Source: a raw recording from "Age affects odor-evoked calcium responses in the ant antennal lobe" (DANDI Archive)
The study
The authors image calcium in the antennal lobe of living clonal raider ants (Ooceraea biroi) given general odorants, alarm pheromones or paraffin oil solvent, and ask whether odour coding differs between young nurse-like ants (about two weeks old) and older forager-like ants (about two months old).

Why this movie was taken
It is one of many recordings across ants, odours and two concentrations (3% and 48%). This 61-day-old worker received 3% propionic acid, a general odorant, triggered from 2.4 to 7.4 s; the same ant has another recording with this odour. GCaMP6s (brighter when calcium rises) is in Orco-positive olfactory sensory axons in the glomeruli. Two-photon imaging, right antennal lobe; up is lateral, right anterior (picture may be rotated or mirrored). Top row: mean of 4 planes 25-70 µm deep; bottom: mean of 4 planes 85-130 µm deep. Left: fluorescence, contrast set per row. Right: dF/F against the first 3 volumes, dark grey no change, brighter a rise, black a fall. 40 volumes, 1.21 s apart, 0 to 47.18 s; 0.385 µm per pixel. Only 8 of 33 planes are used, so other glomeruli are missed. Planes are aligned in x and y only: depth shifts can cause flicker or mottling, and bleaching slow dimming.

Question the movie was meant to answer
Does calcium change in the antennal lobe around the odour, and if so where, when and for how long?

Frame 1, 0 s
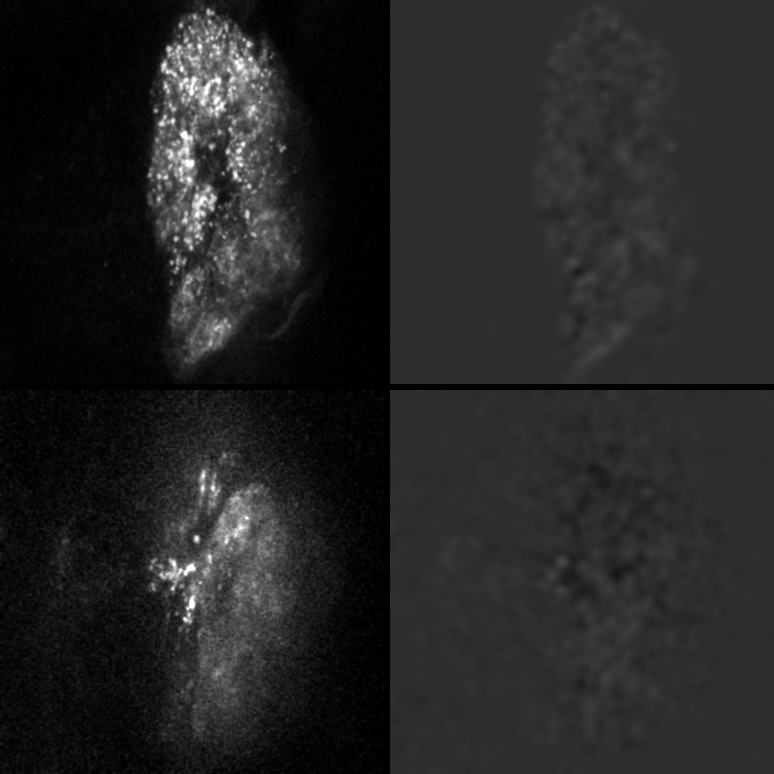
The antennal lobe here is at rest, waiting for an odour. Olfactory sensory neurons in the antenna send axons into this lobe, where they end in glomeruli, generally one per receptor type, and synapse onto projection neurons and local interneurons. Odour binding to a receptor-Orco channel depolarises the neuron, spikes reach its terminals, calcium enters, drives transmitter release and brightens GCaMP6s. Each odour should therefore excite its own set of glomeruli. Female ants have about 270 to 500 (PMC11160473), and only some are sampled here.

In the shallow planes, axon terminals fill an elongated lobe with dense bright puncta, probably boutons or axon swellings, around a dimmer core; toward the medial end the label is more diffuse. Deeper, a compact group of bright processes lies on the posterior side of a hazier neuropil. This brightness reflects sensor amount and resting calcium, so bright glomeruli are not necessarily active ones.

The dF/F maps show only fine mottling and no glomerulus-shaped rise, though this volume belongs to its own baseline and would look flat even with steady spontaneous firing. The propionic acid puff is triggered at 2.4 s and reaches the antenna somewhat later. In flies, several carboxylic acids are detected by ionotropic receptors (PMC8575457), which work without Orco, so a sparse response in these axons, or none, is plausible.

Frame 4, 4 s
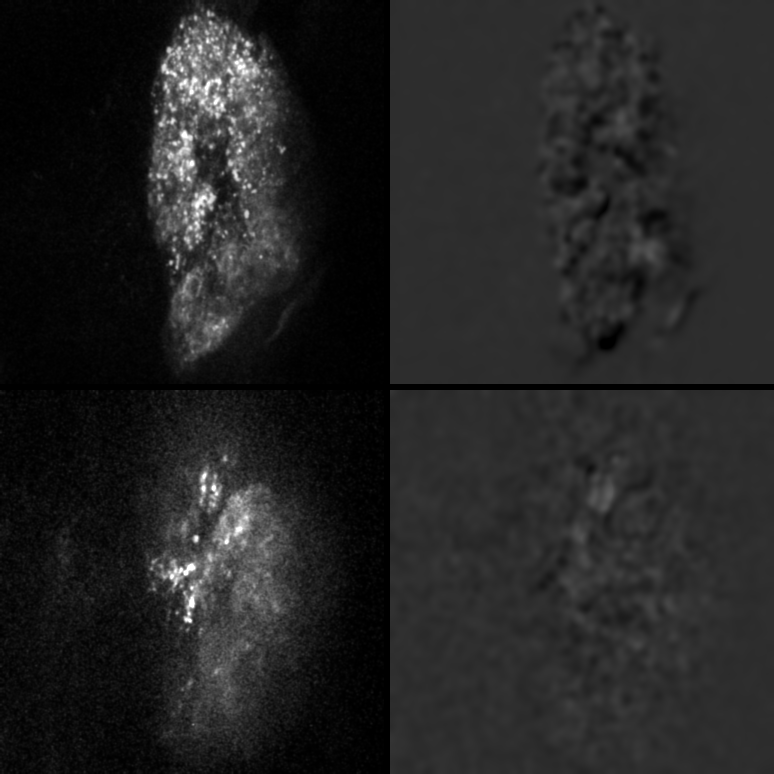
About a second after the odour trigger, the lobe as a whole has shifted slightly, and no glomerulus can yet be called active with confidence. In the shallow planes, small rises and falls now sit side by side across the neuropil. The medial tip darkens strongly, and the thin fibre outside the lobe shows a bright edge against a dark one, as expected if tissue moved in depth or deformed. The ant may have moved its antennae or head muscles on sensing the puff, but that is a guess. The same ant's lobe mottles in the same way, in the same volume, when it is given ethylpyrazine, so this movement is not a sign of propionic acid coding.

Two patches could be real calcium entry: a faint rise on the anterior side of the medial half, and another deeper, about 15% over the posterior-lateral bright processes. The shallow one borders dark areas, so displacement could explain it. GCaMP6s rises over hundreds of milliseconds, so odour-driven terminals should keep brightening while the puff lasts.

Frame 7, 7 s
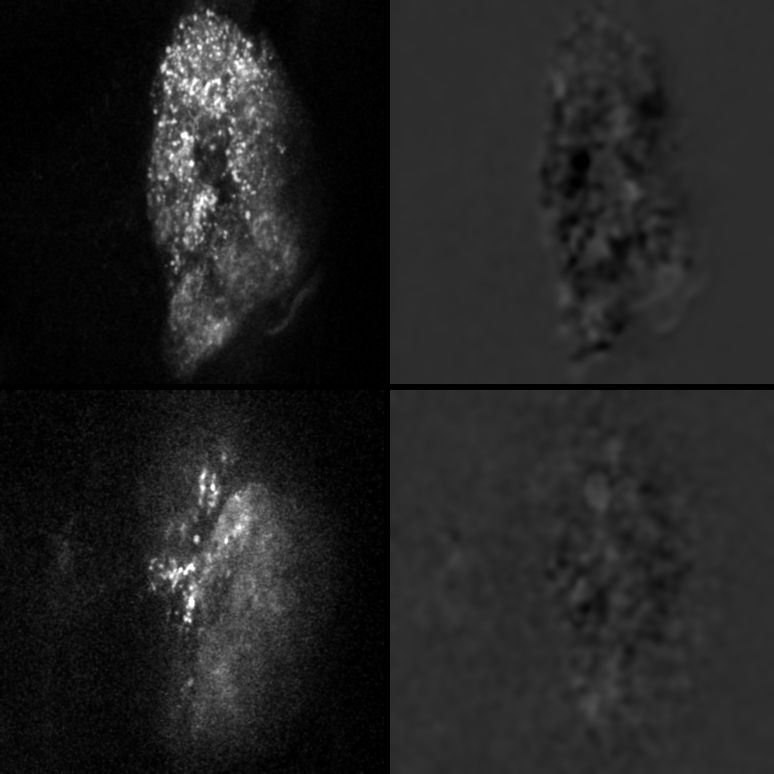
No Orco-positive terminals yet show a trustworthy propionic acid response, although the puff is nearly over. The deep patch over the posterior-lateral bright processes rises to about 20% near 5 s and falls back to about 7% by 7 s, leaving a faint, smooth oval while neighbouring neuropil slips below baseline. One glomerulus with raised calcium could look like this, and its fade during the puff could be receptor adaptation or presynaptic inhibition, known in flies. The evidence against is stronger. In the same ant's other recording with this odour, that place shows no rise at this time, while with ethylpyrazine it rises by about 10%. Movement started by the puff, or a response to the puff itself, explains the oval better than odour coding does.

The shallow anterior-medial patch has lost its earlier form, so it was probably displacement. The lobe is still moving: the medial tip has partly recovered, darkening now spreads through the shallow terminals, and the fibre outside stands out more clearly. That darkening therefore cannot be read as suppressed firing.

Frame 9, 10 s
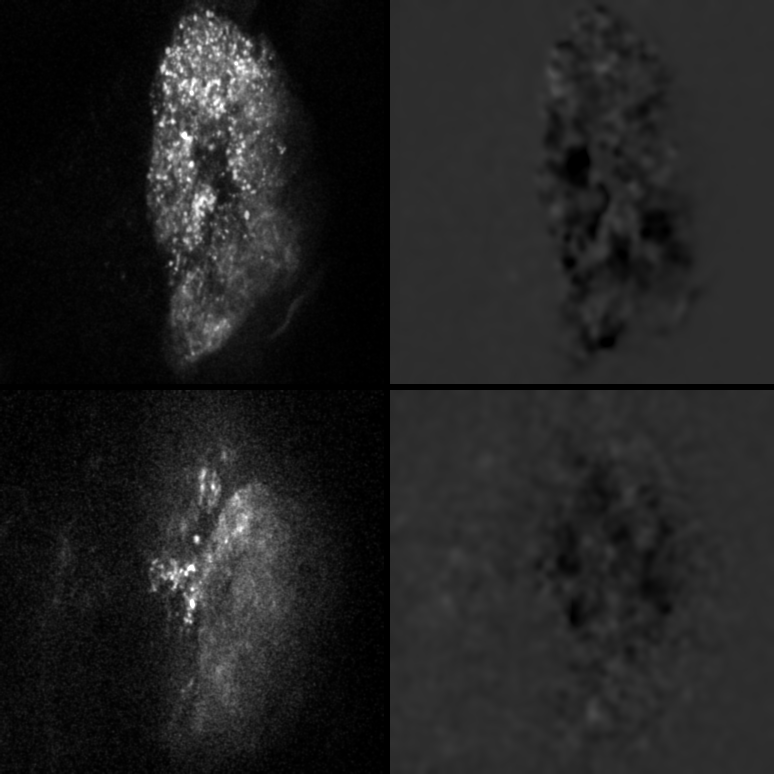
The antennal lobe passes the end of the puff without any glomerulus clearly switched on. The deep posterior-lateral oval is gone about a second after offset and drops to roughly 12% below baseline, along with some of the surrounding deep neuropil. Terminals that stop firing, clear their calcium and then fall silent could do this, but tissue moving in depth explains it more simply, because the medial tip darkens sharply again at the same moment.

In the shallow planes, the anterior-medial terminals show a small rise beside a dark area at 8 s, then are mostly dark and dimmer in raw fluorescence by 10 s, a reversal that suggests displacement rather than sustained odour coding. A compact dark patch on the posterior side, present since 7 s, persists. The same region also darkens by now in this ant's ethylpyrazine recording, so it is unlikely to be inhibition by propionic acid.

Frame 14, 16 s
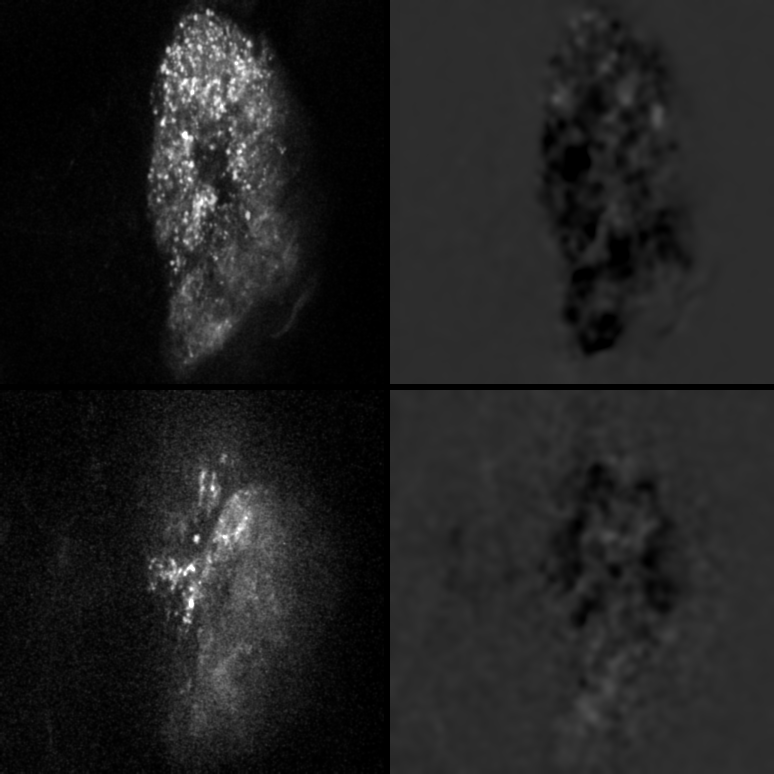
The first sign of a lasting glomerular signal may be starting, several seconds after the puff. A narrow rise lies on the anterior edge of the lateral shallow neuropil: barely visible at 11 s, about 20% by 13 s, and still there at 16 s. In the same ant's other recording with propionic acid, a similar streak appears at the same place between about 10 and 13 s. That repeat makes delayed calcium entry into a few Orco-positive terminals more likely than chance displacement, though the signal is too small here to decide.

The rest of the lobe settles into a dimmer state. In the shallow planes, darkening deepens along the posterior side and spreads through the medial end. Deeper, it sits mostly around the neuropil's margins while the core stays nearer baseline. A slow depth shift, with some bleaching, probably explains most of this, because losses follow tissue edges and bright structures.

The faint rise at the deep medial end fluctuates, and brightening among the lateral processes at 12 s reverses by the next volume, so neither is convincing activity.

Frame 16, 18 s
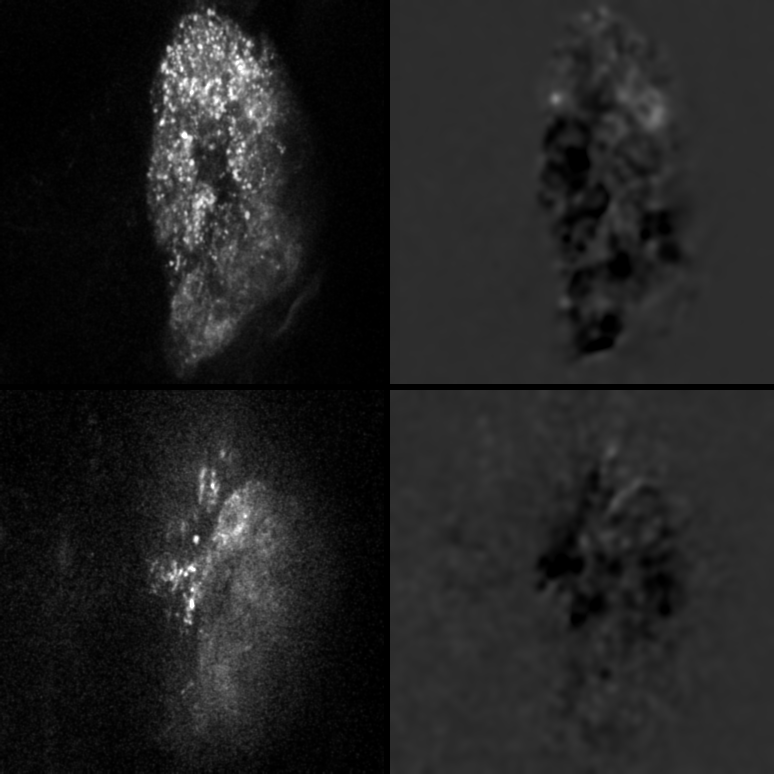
One glomerulus of Orco-positive terminals now appears to raise its calcium, about ten seconds after the puff. On the anterior edge of the lateral shallow neuropil, the narrow rise widens at 17 s and by 18 s forms a ring around a darker core, averaging about 20% above baseline and faintly visible in raw fluorescence. Sensory axons ending mainly around a glomerulus's rim could produce this shape.

The same glomerulus brightens, with the same onset on its rim, at about 15 to 16 s in this ant's other recording with propionic acid, but not at this time in its ethylpyrazine recording. That makes a slow, odour-related calcium rise the better explanation, with depth drift the main alternative. Why it comes so late is open: slow arrival of a dilute acid at the antenna, or a slowly building response, are guesses.

The lobe is also moving. The deep posterior processes darken abruptly between 17 and 18 s, the faint deep medial rise disappears, and a thin curved bright edge appears in the lateral deep neuropil. These changes do not share the ring's shape or steady growth.

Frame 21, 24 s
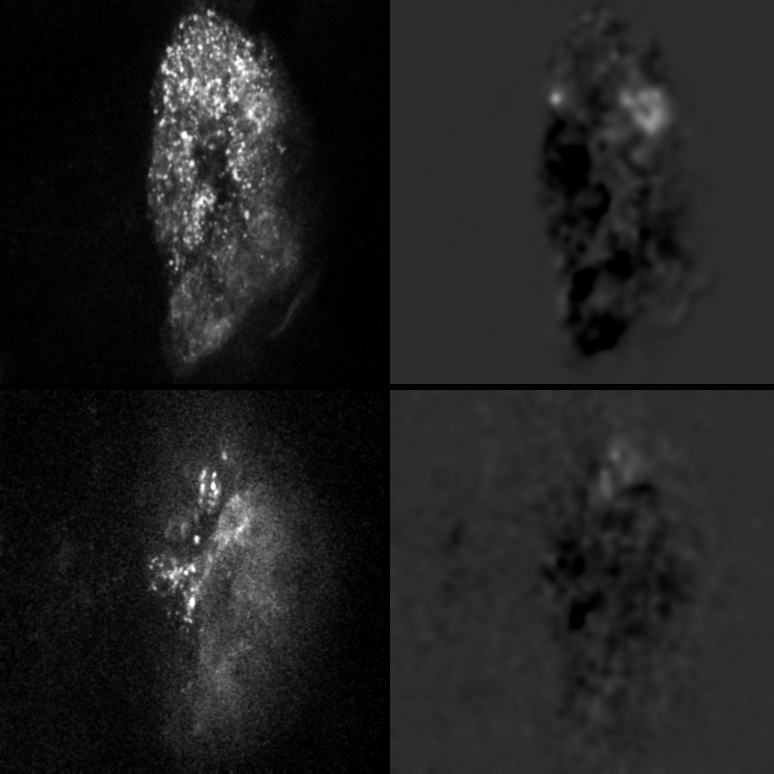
The ring-shaped glomerulus of Orco-positive terminals keeps recruiting calcium while the rest of the lobe shows no such pattern. Between 18 and 24 s it roughly doubles, from about 20% to nearly 40% above baseline. Its rim thickens, the core partly fills, and the raw puncta there brighten without changing position. The medial tip lightens at 19 s and darkens again by 21 s without a matching reversal in the ring, which argues against movement as its cause.

Building some 16 s after odour offset is late, but the same glomerulus follows nearly the same course in this ant's other recording with propionic acid, and stays below baseline with ethylpyrazine even though the lobe darkens in a partly similar pattern. A slow response to this odour is therefore likely. A spot on the opposite, posterior edge also persists near 20 to 25%; it is small and much weaker evidence.

Deeper, the posterior processes recover slightly, a faint rise develops at the lateral end, and the neuropil's outline there changes, which suggests that tissue is also moving in depth.

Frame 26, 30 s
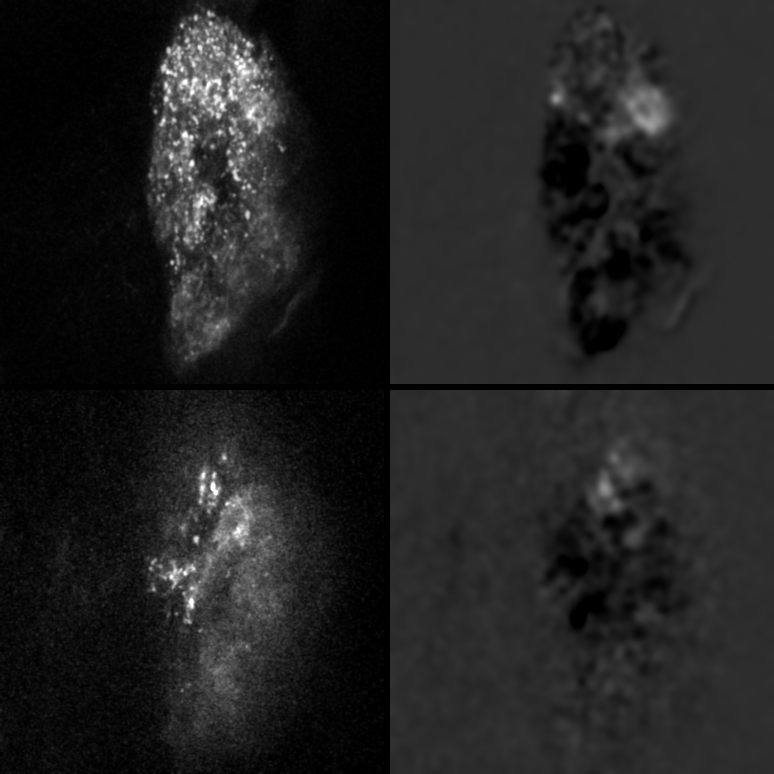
The active glomerulus on the anterior edge of the lateral shallow neuropil reaches a first plateau. Its signal climbs from about 40% at 24 s to nearly 50% at 27-28 s, then eases back to just over 40% at 30 s, while the rim closes more completely around a core that is still darker. GCaMP6s itself decays within a few seconds, so a calcium signal held this long needs continuing calcium entry into these terminals. That is plausible: in flies, calcium in receptor-neuron terminals stays high through two minutes of odour although firing adapts (PMC6581506), and some of these axons stay active after an odour ends (PMC5960692). Odour lingering near the antenna could also maintain it, which is a guess.

The rest of the lobe is still shifting slightly. The medial-anterior shallow neuropil lightens at 28 s and darkens again by 30 s. Deep down, the rise at the lateral end weakens at 27 s, then returns as small bright spots between the bright processes and the neuropil tip, where structures sliding past each other could produce it.

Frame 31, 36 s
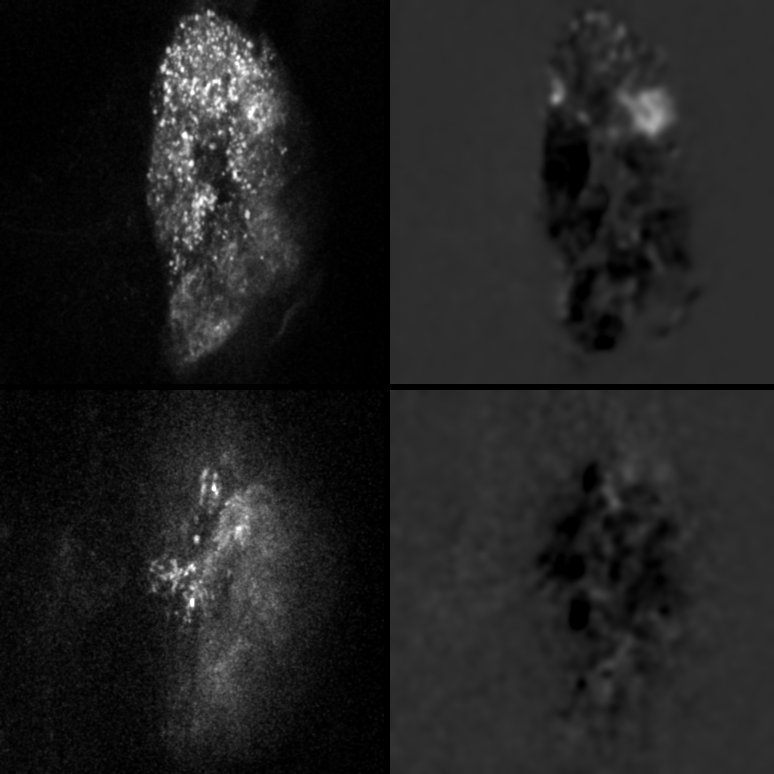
The lobe shifts again nearly half a minute after the puff, and the deep signals change with it while the active glomerulus holds. The rise among the lateral Orco-positive processes peaks at 31 s, fades by 33 s and is largely gone by 36 s, when one of those processes falls below baseline. Around 34 s the anterior deep neuropil darkens and a faint curved outline appears briefly in tissue posterior to the lobe, outside the labelled glomeruli. Signal changing there too points to tissue moving in depth rather than terminals firing.

The glomerulus on the anterior edge of the lateral shallow neuropil dips to just under 40% at 31-33 s, during this shift, then recovers to about 50% by 35-36 s. Its core is partly filled and its rim is a distinct loop in raw fluorescence. Movement therefore modulates its signal by roughly a quarter but does not create or remove it, as expected if calcium stays raised in terminals that slide slightly through the planes. In the same ant's other recording with propionic acid, this glomerulus is also still raised at this time.

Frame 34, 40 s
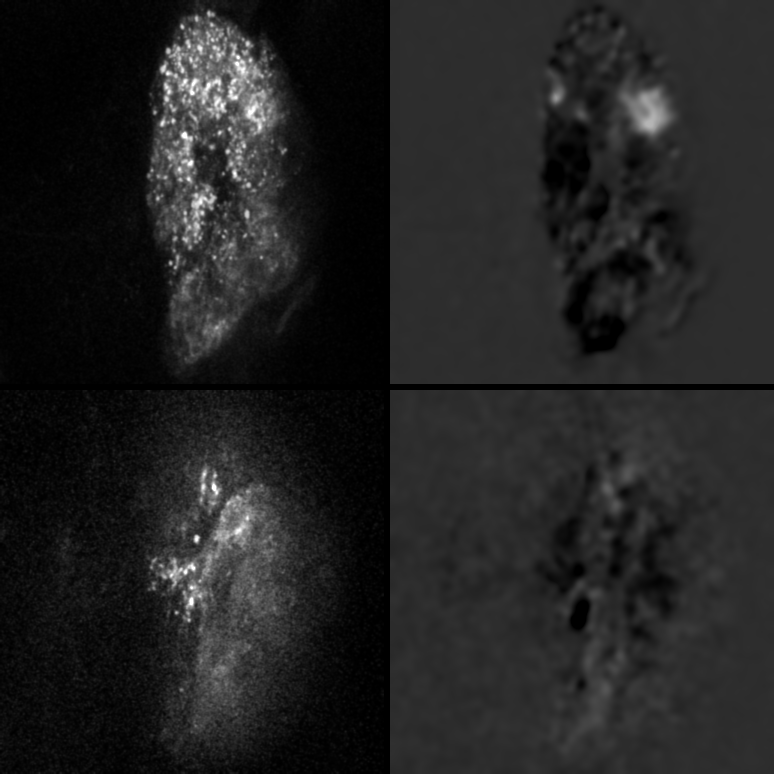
The lobe shifts again at about 40 s, and the deep Orco-positive processes regain signal as it does. The lateral process that was below baseline at 36 and 38 s shows a small bright spot at 39 s, which weakens by 40 s. The darkening over the posterior processes also shrinks, while a faint streak lightens toward the medial end. In the shallow planes, the medial tip darkens at 40 s, and the fibre outside the lobe changes from one curved line to a blurred double one. A calcium change alone would not reshape a fibre, so these coincident changes probably come mostly from movement in depth.

The active glomerulus on the anterior edge of the lateral shallow neuropil stays raised throughout, climbing slightly from about 50% to 57%, with its core still slightly darker. Its independence from this movement supports continuing calcium entry into its terminals more than 30 s after the puff. No further glomerulus joins it, so if this is the response to propionic acid, it is confined to very few of the sampled glomeruli.

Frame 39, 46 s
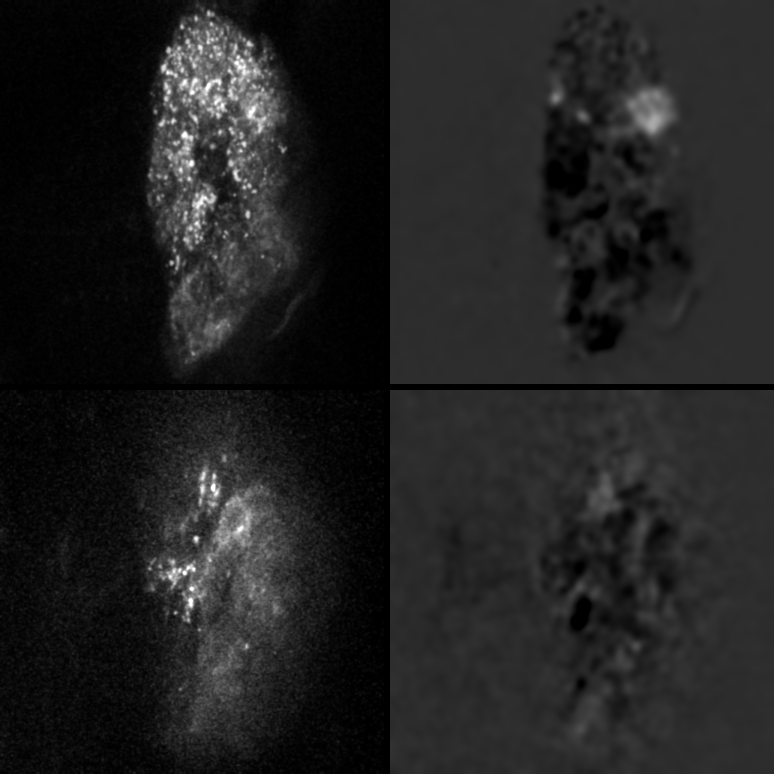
The active glomerulus passes its peak and begins to lose signal while the lobe around it keeps shifting. On the anterior edge of the lateral shallow neuropil, its Orco-positive terminals reach about 60% above baseline at 42 s, with the core almost filled, then fall steadily to about 46% by 46 s as the darker core shows again. A slow fall in calcium as firing or lingering odour declines could do this, with drift and bleaching probably adding to it. In the same ant's other recording with propionic acid, the same glomerulus also eases by a few percent after 42-44 s.

Deeper, a small rise at the lateral tip of the neuropil holds from 42 s, and the raw label there traces a loop around a darker centre. That loop can already be seen in earlier volumes, so it is existing structure rather than a newly active glomerulus. The neighbouring neuropil darkens at 45 s and the fibre outside the lobe changes shape again, so displacement probably contributes.

The brief deep oval during the puff has no counterpart in the repeat, so the shallow glomerulus is the only convincing candidate for a response.

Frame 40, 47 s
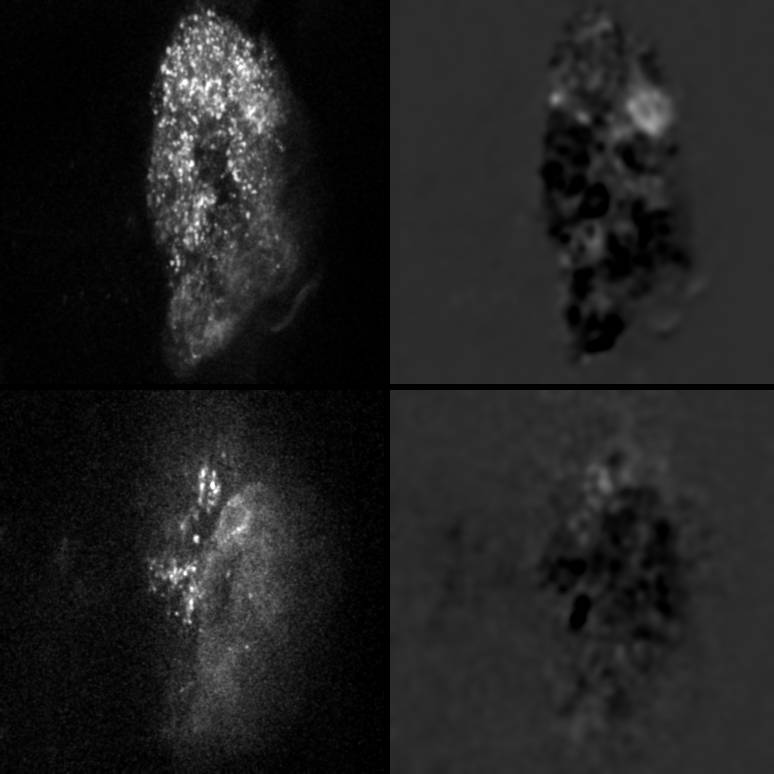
The lobe shifts once more in the last volume, and the active glomerulus of Orco-positive terminals continues its slow decline. Its signal drops from about 46% to 41% and the ring stays open around a darker core, continuing the fall since 42 s, while the fibre outside the lobe thickens and bends and the deep neuropil darkens broadly. Movement may account for part of this last step, but the trend began before it.

Deeper, the rise at the lateral tip breaks into small spots along the bright processes, as slightly displaced axon swellings would.

Forty seconds after the puff, the glomerulus is still well above rest. The recording therefore ends without showing when its terminals return to baseline. Its reappearance in the ant's other recording with propionic acid makes a slow, lasting response the best reading; unsampled glomeruli could have responded as well.

